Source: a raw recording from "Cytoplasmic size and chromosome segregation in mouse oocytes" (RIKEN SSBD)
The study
The authors artificially halve or double the cytoplasm of mouse oocytes, film them alongside controls, and ask whether cytoplasmic volume affects the spindle and chromosomes in meiosis I.

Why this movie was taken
It is one of many live recordings made to compare oocytes of different cytoplasmic size. Whether this oocyte is halved, doubled or a control was not recorded, nor was its stage at the first frame. Left panel: confocal fluorescence, a maximum projection of 11 planes 4 µm apart, so depth is lost. The archive names no markers: green (EGFP channel) is probably spindle microtubules and magenta (mCherry channel) probably chromosomes, both inferred. Right panel: transmitted light, middle plane only. The field is 53 µm wide (0.119 µm per pixel in the raw data). There are 162 frames, about 5.17 min apart, from 0 to 831.9 min; 26 are missing and black. Whole-field jumps are probably the microscope re-centring. Images are smoothed, gamma 0.8, with one fixed contrast per channel, so a weak channel may show mostly background; bleaching is uncorrected. No treatment during filming is stated.

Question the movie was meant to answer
How do the green and magenta signals and the transmitted-light view of this oocyte change over the recording, and when?

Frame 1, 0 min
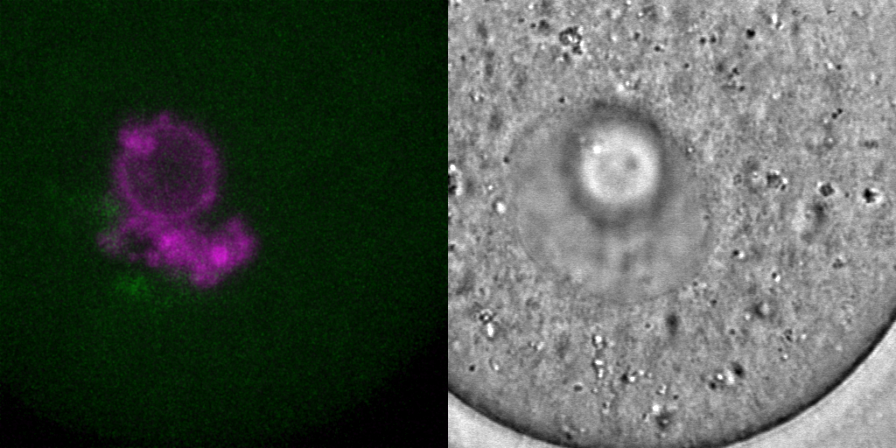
This is a fully grown mouse oocyte still in prophase I of meiosis. Its large nucleus, the germinal vesicle, is visible in transmitted light as a smooth, organelle-poor disc about 24 µm across in granular cytoplasm, with a prominent nucleolus inside. The chromatin, probably the mCherry signal, forms a ring around the nucleolus and a clumped mass beside it. This resembles the "surrounded nucleolus" arrangement, which in other work marks transcriptionally quiet oocytes competent to mature.

The probable microtubule marker is mostly diffuse, with no spindle. One faint patch at the nuclear margin and a weaker one near the nucleolus may be microtubule-organising centres, since mouse oocytes lack centrioles and use such centres instead.

Normally, Cdk1 activation breaks down the nuclear envelope, the chromosomes condense, and microtubules gather around them into a ball that becomes bipolar. The spindle then moves to the cortex, and anaphase I sends half of the chromosomes into a small polar body. The study asks whether cytoplasmic volume, which supplies spindle components and dilutes nuclear factors, alters spindle assembly and chromosome segregation. This oocyte's size class is unknown. The nuclear outline still looks continuous, so envelope breakdown has probably not happened, though it could be close.

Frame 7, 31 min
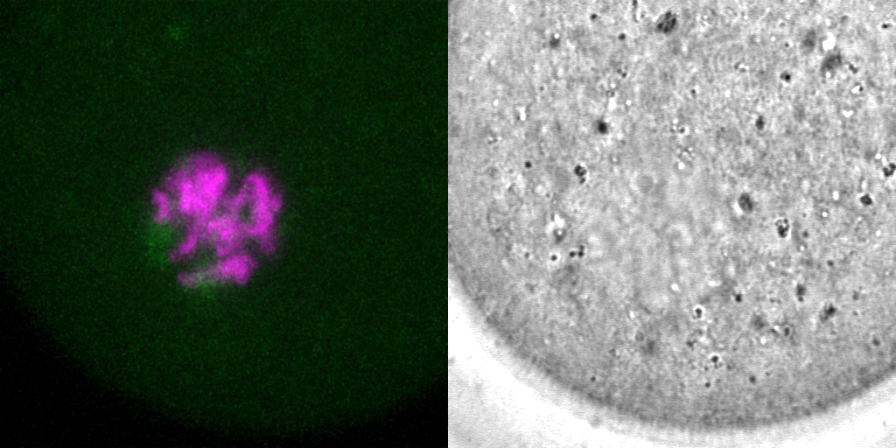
The oocyte has left prophase arrest: its germinal vesicle breaks down between 16 and 21 min. At 16 min the organelle-poor nucleus and its nucleolus, ringed by chromatin, are still present; one frame later the nuclear outline, nucleolus and ring are all gone. A focus shift could hide the nucleus in transmitted light, but not also remove the ring from the projection. Cdk1 activation probably drives this, phosphorylating lamins and nuclear pores and dispersing the nucleolus. Loss of transcription is an unlikely trigger, because surrounded-nucleolus oocytes are already transcriptionally quiet [PMC8082495].

The ring chromatin collapses into a bright mass, and by 31 min the chromatin has drawn into a cluster about 16 µm across, with thicker, better-separated clumps. Condensation and compaction both probably concentrate the signal.

The two probable microtubule-organising centres are clearer at 16 min, before breakdown, and later lie against one side of the chromosomes. They could now begin nucleating microtubules around the chromosomes, but no microtubule ball or spindle is visible yet.

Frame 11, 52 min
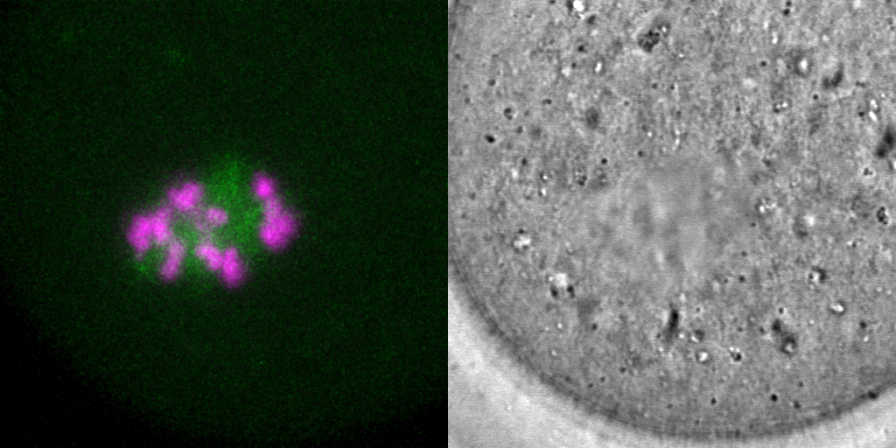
The oocyte begins spindle assembly: the probable microtubule marker builds up among the chromosomes, and the chromosomes spread apart. At 36 min this signal is still mostly two patches beside the chromosomes, near the probable organising centres. By 41 min it also fills a gap between two chromosome groups, and by 52 min it is a broader, brighter mass about 10 µm across, with most chromosomes around its edge. Ran-GTP made at chromatin and the organising centres probably drive this nucleation together.

The chromatin resolves from a tangled cluster into short, thick, separate bodies and spreads from about 16 to 20 µm along its longer axis. Continued condensation explains the shape change. Growing microtubules and chromosome-arm motors probably push the chromosomes outward, as in the microtubule ball of other mouse oocytes, although projection could exaggerate their peripheral placement. Fewer bodies than the expected 20 bivalents are distinguishable, so several must overlap. No two-poled spindle is evident yet. Organelles still stay out of the region around the chromosomes.

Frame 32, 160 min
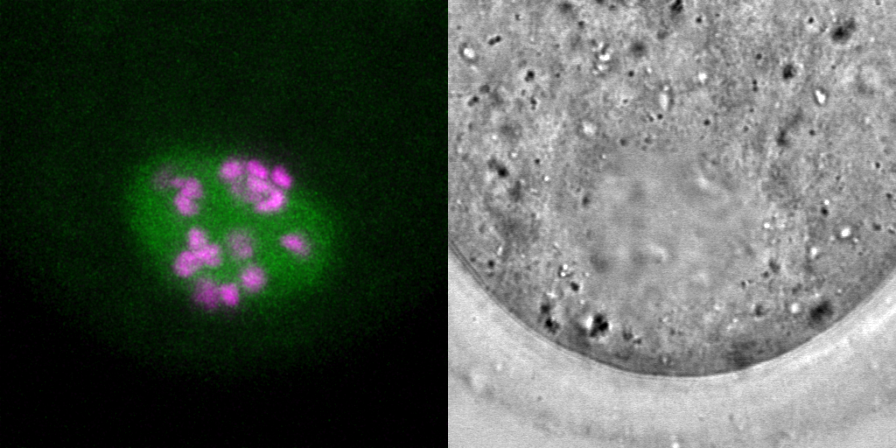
The oocyte converts its microtubule ball into an elongated, probably bipolar spindle, and its chromosomes begin to gather toward the equator. From 72 to 103 min the probable microtubule marker fills a rounded mass, with chromosomes spread mostly around its edge, some probably lying on its upper or lower surface. By 103–124 min roughly 17 bodies are distinguishable, close to the expected 20 bivalents, so individualisation is nearly complete.

Elongation is clear at 124 min, and by 160 min the structure measures about 26 by 18 µm. Kinesin-5 sliding antiparallel microtubules probably drives this, with organising centres sorted to broad poles. At 124 min chromosomes still reach the ends; by 160 min the microtubules extend past them and most chromosomes lie in groups flanking the middle. This suggests an early prometaphase belt, but there is no metaphase plate.

The spindle centre lies nearer the visible cortex (about 24 to 17 µm). Migration is possible, but a shifted optical section could contribute.

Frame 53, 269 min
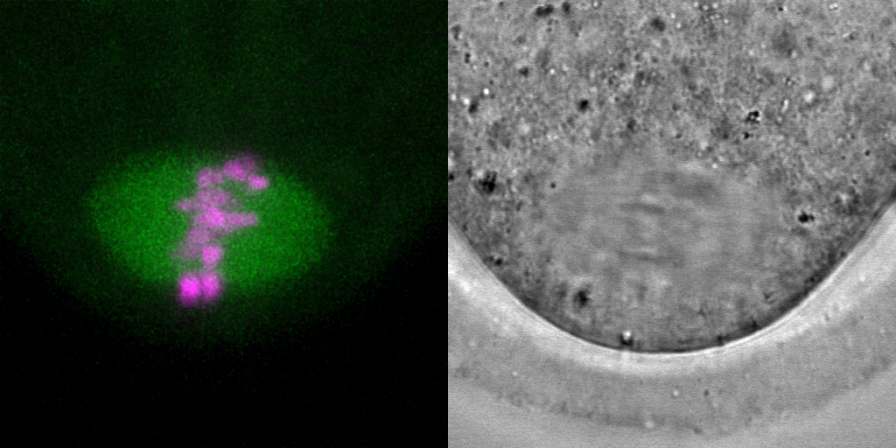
The oocyte congresses its chromosomes onto a metaphase-like plate, mostly late in this interval. From 176 to 217 min the bivalents still occupy a broad band, so the gathering suggested at 160 min was not yet steady. Many are elongated along the spindle axis by 196–217 min, consistent with kinetochores pulling toward opposite poles. They remain scattered at 233 min, yet by 269 min nearly all lie in a ragged plate about 18 µm across the middle. Maturing kinetochore–microtubule attachments probably drive this, with chromosome-arm motors assisting. The uneven plate means that full alignment and correct attachment cannot be assumed.

The spindle is now a clearer barrel, about 29 by 17 µm, with broad poles free of chromosomes. It has turned nearly parallel to the nearest cortex, whose distance from the spindle centre changes little (about 18 to 16 µm). Neither pole leads toward that cortex, so decisive migration is not yet shown, and homologues have not separated.

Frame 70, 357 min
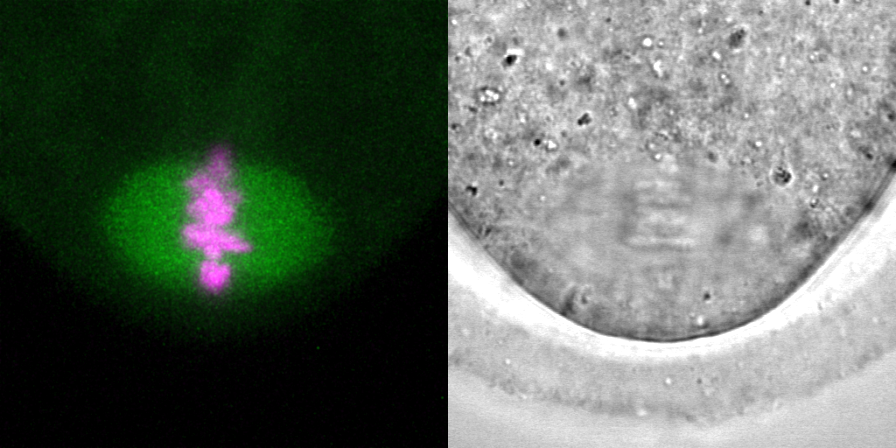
The oocyte tightens its chromosomes into a more convincing metaphase I plate, while homologues stay together. The plate at 269 min was not yet stable: at 284 min the bivalents again occupy a band about 11 µm wide, with several clearly off the equator. One still lies off it at 310 min, but by 326–357 min most of the plate is only about 5–6 µm thick. Repeated release and remaking of faulty kinetochore attachments, probably through Aurora kinases, could explain this slow, back-and-forth alignment.

At 357 min transmitted light shows a ladder of bars across the equator, parallel to the spindle axis. These are probably bivalents under tension, pulled toward opposite poles but held by cohesin. One long body still projects from the plate, so complete alignment is unproven.

The spindle changes little in size (about 27 by 15 µm) and rocks slightly without turning a pole toward the cortex. Its centre lies about 14 µm from the cortex, too small a change to establish migration.

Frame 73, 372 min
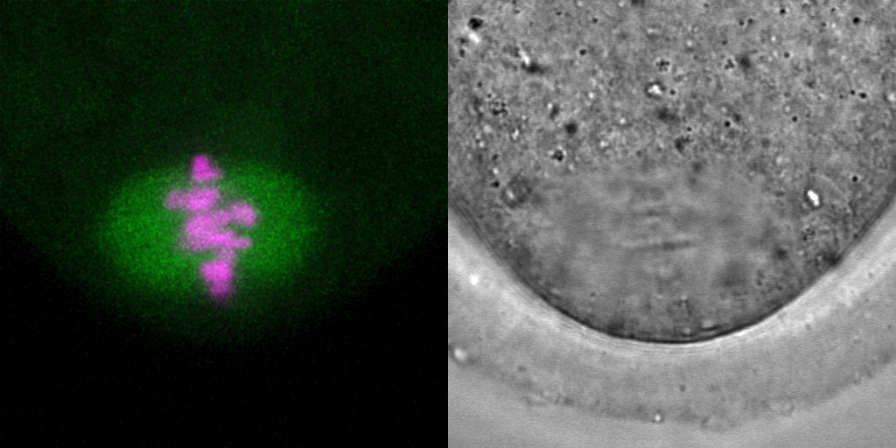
The oocyte loosens its metaphase plate again rather than entering a clear anaphase, so the tight alignment at 357 min was not a stable endpoint. Small chromosome bodies already sit either side of the equator at one end of the plate by 362 min. By 372 min several protrude toward opposite poles, and the chromosomes occupy a band about 11 µm wide, up from about 8 µm including the projecting body, as wide as at 284 min.

Uneven kinetochore pulling and continuing correction of attachments could produce this. Early homologue separation is another possibility, but two poleward groups with a clear gap have not formed. Transmitted light still shows a few thin bars spanning the equator, probably bivalents under tension, which favours cohesin still holding homologues together.

The spindle remains a broad barrel about 25–27 µm long, with no anaphase-like elongation. It stays nearly parallel to the cortex, about 13–14 µm away, so migration is still not evident.

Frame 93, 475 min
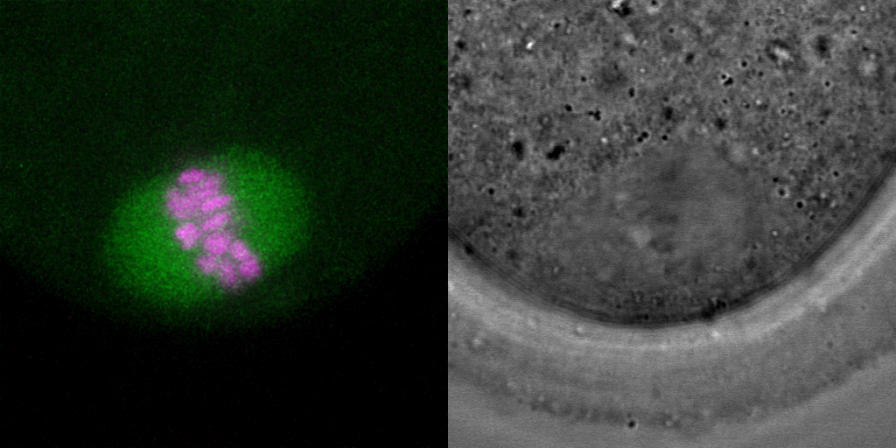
The oocyte remains in metaphase I but regathers its chromosomes, and its spindle takes on a new tilt. The loosening at 372 min was therefore not the start of anaphase. One body still reaches poleward at 408 min, but by 475 min the chromosomes form a compact band about 7–8 µm wide and 14–16 µm long. Rounded bodies sit side by side across it at 460–475 min. They may be stretched bivalents, or bivalents overlapping in projection; no clear gap divides them into two sets. Attachment correction probably continues, with the spindle checkpoint restraining separase and so preserving cohesin.

Between 424 and 460 min the spindle tilts about 20–25°, and one pole now lies closer to the cortex. Its centre is about 12 µm from the cortex, down from about 14 µm at 372 min. Actin-driven migration could explain this small approach, but transmitted light now shows a smaller, blurred clear zone without distinct bars, so oocyte rotation or a changed optical section could contribute. The spindle, about 25 by 18 µm, shows no anaphase elongation.

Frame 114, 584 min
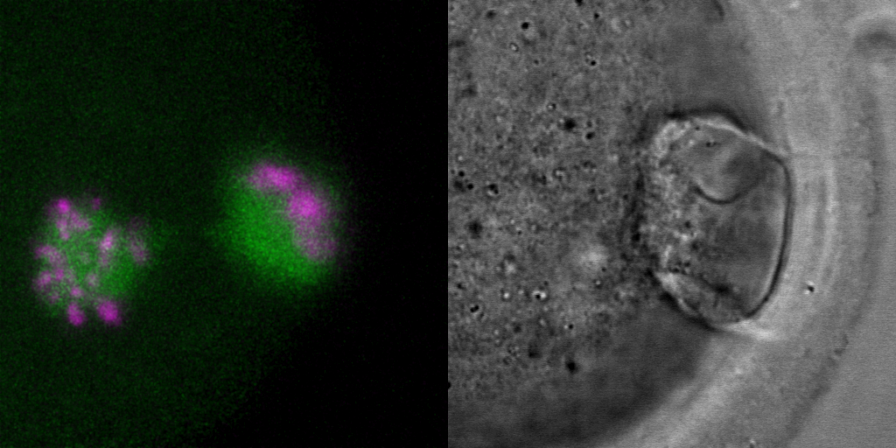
The oocyte completes anaphase I and extrudes its first polar body, then begins building the meiosis II spindle. The plate splits into facing rows from about 481 min and is clearly coming apart by 491 min, about 7.8 h after envelope breakdown, within the 7–9 h reported for other mouse oocytes [PMC6168559]. APC/C has probably activated separase, which cleaves arm cohesin. By 496 min the two chromosome sets lie about 16 µm apart, with one body trailing toward the midzone.

The cortex, still smooth at 491 min, has pushed out two bulges by 496 min, one near each set, with an inward notch facing the midzone. The spindle axis then swings by about 50° between 501 and 522 min, so that one set lies nearer the cortex and only that side grows outward. Paired bulges followed by spindle rotation are described for meiosis II, where furrow ingression and cortical attraction of chromosomes break the symmetry [PMC8448345]; a similar mechanism may act here, although whole-oocyte rotation could contribute.

The microtubule marker roughly doubles in peak brightness between the sets by 517 min, then is pinched into an hourglass by 558 min, probably by the actomyosin ring. A small body lies near the oocyte-side neck at 563–574 min, possibly the same laggard. The bridge still joins the two cells at 574 min and is gone at 584 min, when a polar body about 17 by 25 µm is outlined. The oocyte's chromosomes separate into individual bodies around a new microtubule ball without visibly reforming a nucleus, while the polar body's set stays a curved band. The two sets carry similar projected signal at 496–501 min, which argues against a gross imbalance but cannot confirm equal segregation.

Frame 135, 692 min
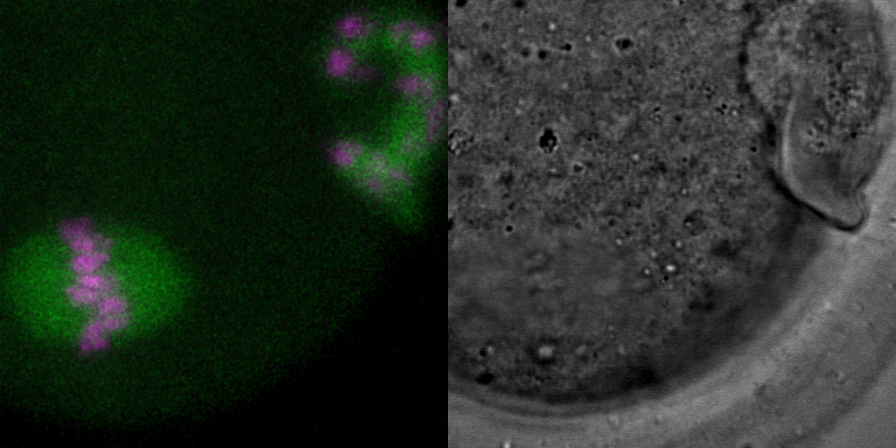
The oocyte rapidly builds a bipolar meiosis II spindle and aligns its chromosomes into a metaphase II plate, which holds through 692 min. At 599 min the spindle is already elongated, with chromosomes scattered across it. By 620 min they occupy a band about 8 µm wide, and by 672 min a plate about 5 µm thick. The same steps took hours in meiosis I. In other mouse oocytes, meiosis I spindles become bipolar slowly and depend on kinetochores, whereas meiosis II cytoplasm holds more of the microtubule crosslinker Prc1 and supports rapid bipolarity without them [PMC7253481]; this could explain the speed here.

The spindle is now a barrel about 22 by 15 µm, lying roughly parallel to the cortex. Its centre comes nearer to the visible cortex, from about 22 µm at 610 min to about 16–18 µm by 687–692 min, while it and the polar body move apart, from about 27 to 40 µm. Spindle movement toward the cortex would fit both, but oocyte rotation or polar body rearrangement could contribute. No chromatid separation follows, consistent with cytostatic arrest by Mos and Emi2, known in other mouse oocytes.

The polar body elongates and bends, and its chromosomes split from a band into clumps along an arc amid diffuse microtubule marker. It forms no clear bipolar spindle, probably because its cytoplasm cannot organise one.

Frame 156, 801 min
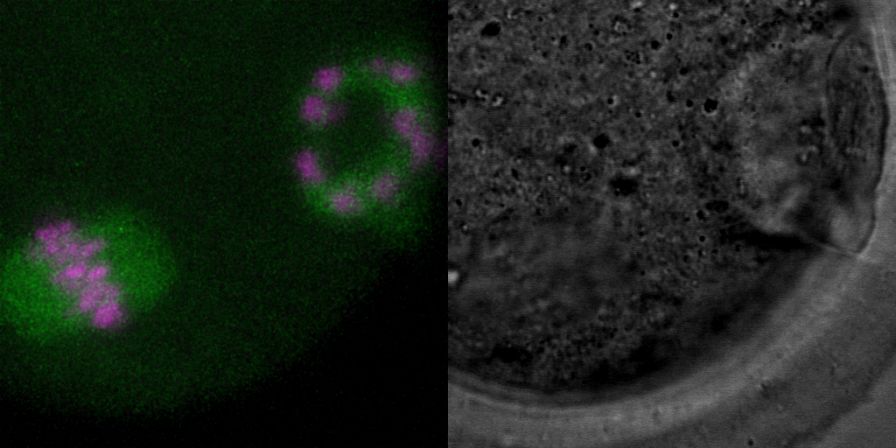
The oocyte stays in metaphase II, consistent with cytostatic arrest, while its spindle turns without migrating clearly. Apart from a slight widening at 703–708 min, the plate remains about 5–6 µm thick through 754 min, then its chromosomes become more staggered, in a band about 7–8 µm wide at 760–791 min. The plate tilts about 20–25° between 744 and 765 min, and the spindle axis turns the same way more gradually. Uneven kinetochore pulling could spread the chromosomes, but tilt in depth could also widen the projected plate. The spindle does not elongate and no two poleward sets form, so this is not anaphase II. Its centre stays about 15–16 µm from the visible cortex.

The polar body unbends: the fold on its oocyte-facing side, still present at 687–692 min, is almost gone by 698–708 min. Its chromosome clumps meanwhile close their arc into a rounder ring, narrowing the gap on that side from about 11 µm to 8 µm by 744 min, so the change of cell shape may bring the ends together. Microtubule marker follows this ring, still without two poles. Its marker-poor centre overlaps the granular organelles seen in transmitted light, so organelles may exclude microtubules there. The polar body's separation from the spindle partly reverses by 729 min, favouring drift or rearrangement over directed movement.

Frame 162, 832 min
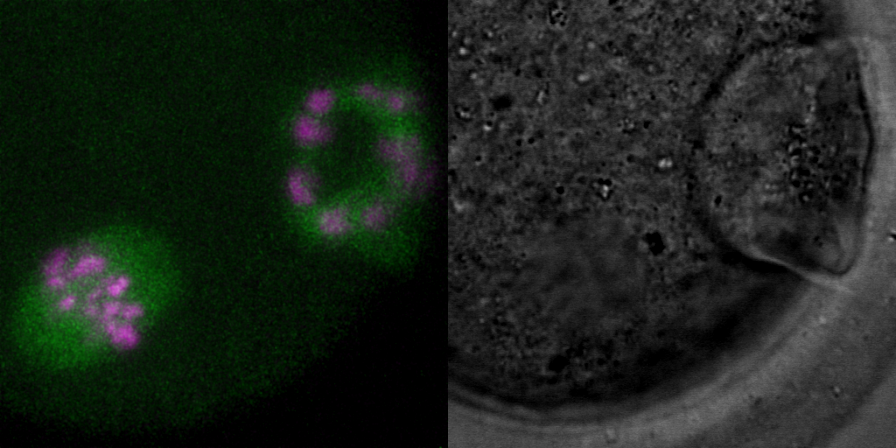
The oocyte ends the recording still in metaphase II, about 2.7 h after its plate formed at 672 min, with no anaphase II. Its chromosomes line up in a band about 5 µm thick at 806 min, then occupy about 8 µm from 811 min onward. By 827–832 min many lie around a sparser centre, as expected for a ring-like plate seen obliquely. A spindle roll in depth probably explains most of this abrupt change, and perhaps the earlier staggering too, although real loosening from uneven kinetochore pulling remains possible. The spindle does not elongate and two separated chromatid sets do not form, consistent with continued cytostatic arrest. It shows no clear migration toward the visible cortex.

The polar body keeps its ring of chromosome clumps and microtubule marker without building two poles. From 816 min a changed optical section reveals dark organelles at the ring's centre, strengthening the idea that organelles exclude microtubules there.

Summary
A mouse oocyte divides very unequally: a spindle without centrioles sorts chromosomes, half leave in a small polar body, and the egg arrests again with its cytoplasm retained. This oocyte leaves prophase arrest when its germinal vesicle breaks down between 16 and 21 min. The probable microtubule marker builds up among the condensing chromosomes by 41–52 min, and the resulting ball elongates into a barrel by 124–160 min. Chromosomes gather on a ragged plate by 269 min, loosen at 279–295 min, tighten at 326–357 min, loosen at 372–382 min and regather by 475 min. Meanwhile the spindle's distance from the visible cortex falls from about 24 to 12 µm, mostly before 269 min, and reaches 10 µm at 491 min; this suggests slow migration but could partly reflect oocyte rotation or section changes. Anaphase I begins at about 481–491 min, two cortical bulges appear by 496 min, the spindle axis swings by 522 min, and the polar body is separated by 584 min. A meiosis II spindle elongates by 599 min and holds a plate by 672 min. No anaphase II follows by 832 min, consistent with cytostatic arrest.

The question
The movie answers this clearly for the main sequence. The chromosome signal changes from a nucleolar ring with clumps (0 min) to separate bodies (160 min), a fluctuating metaphase I plate (269–475 min), two sets (496 min) and a meiosis II band beside polar body clumps (832 min). The probable microtubule signal goes from diffuse to ball, barrel, bright midzone (by 517 min), hourglass (from 558 min) and second spindle (from 599 min). Transmitted light shows the nucleus disappear, an organelle-poor spindle zone, paired cortical bulges and polar body extrusion.

Migration, equal segregation and the final band's widening are only partly resolved. Marker identities are inferred. The visible outline fits circles from about 57 to 72 µm across as the section and cell shape change, so it does not settle the size class, and one oocyte cannot test cytoplasmic volume.

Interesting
1. The metaphase I plate repeatedly loosens (279–295 and 372–382 min) before anaphase, and one body trails at 496 min. This could mean prolonged attachment correction, with one faulty attachment persisting. The fluctuations are fairly certain despite projection; the cause is not. Kinetochore and Mad2 reporters, or mild Aurora inhibition, would test it.

2. The spindle enters anaphase nearly parallel to the visible cortex, two bulges form either side of a notch, and only then does the axis swing so that one set leaves. This resembles meiosis II rotation [PMC8448345], whereas another study of meiosis I describes one protrusion enclosing the leading pole [PMC6168559]. Two other oocytes in this dataset also show near-parallel anaphase spindles with more than one cortical bulge. I am fairly sure of the order, less of the cause; whole-oocyte rotation could contribute. Whole-oocyte 3D imaging and RhoA or actin perturbation would test it.

3. The polar body's chromosomes close into a ring of clumps around organelles as the polar body unbends, with microtubules but no two poles. In another oocyte of this dataset, a rounder polar body about 28 µm across does build an elongated spindle with a chromosome plate, so polar body cytoplasm, shape or organelle crowding may decide this. The ring is clear; its cause is a guess. Organelle and organising-centre markers, or displacing the organelles, would test it.

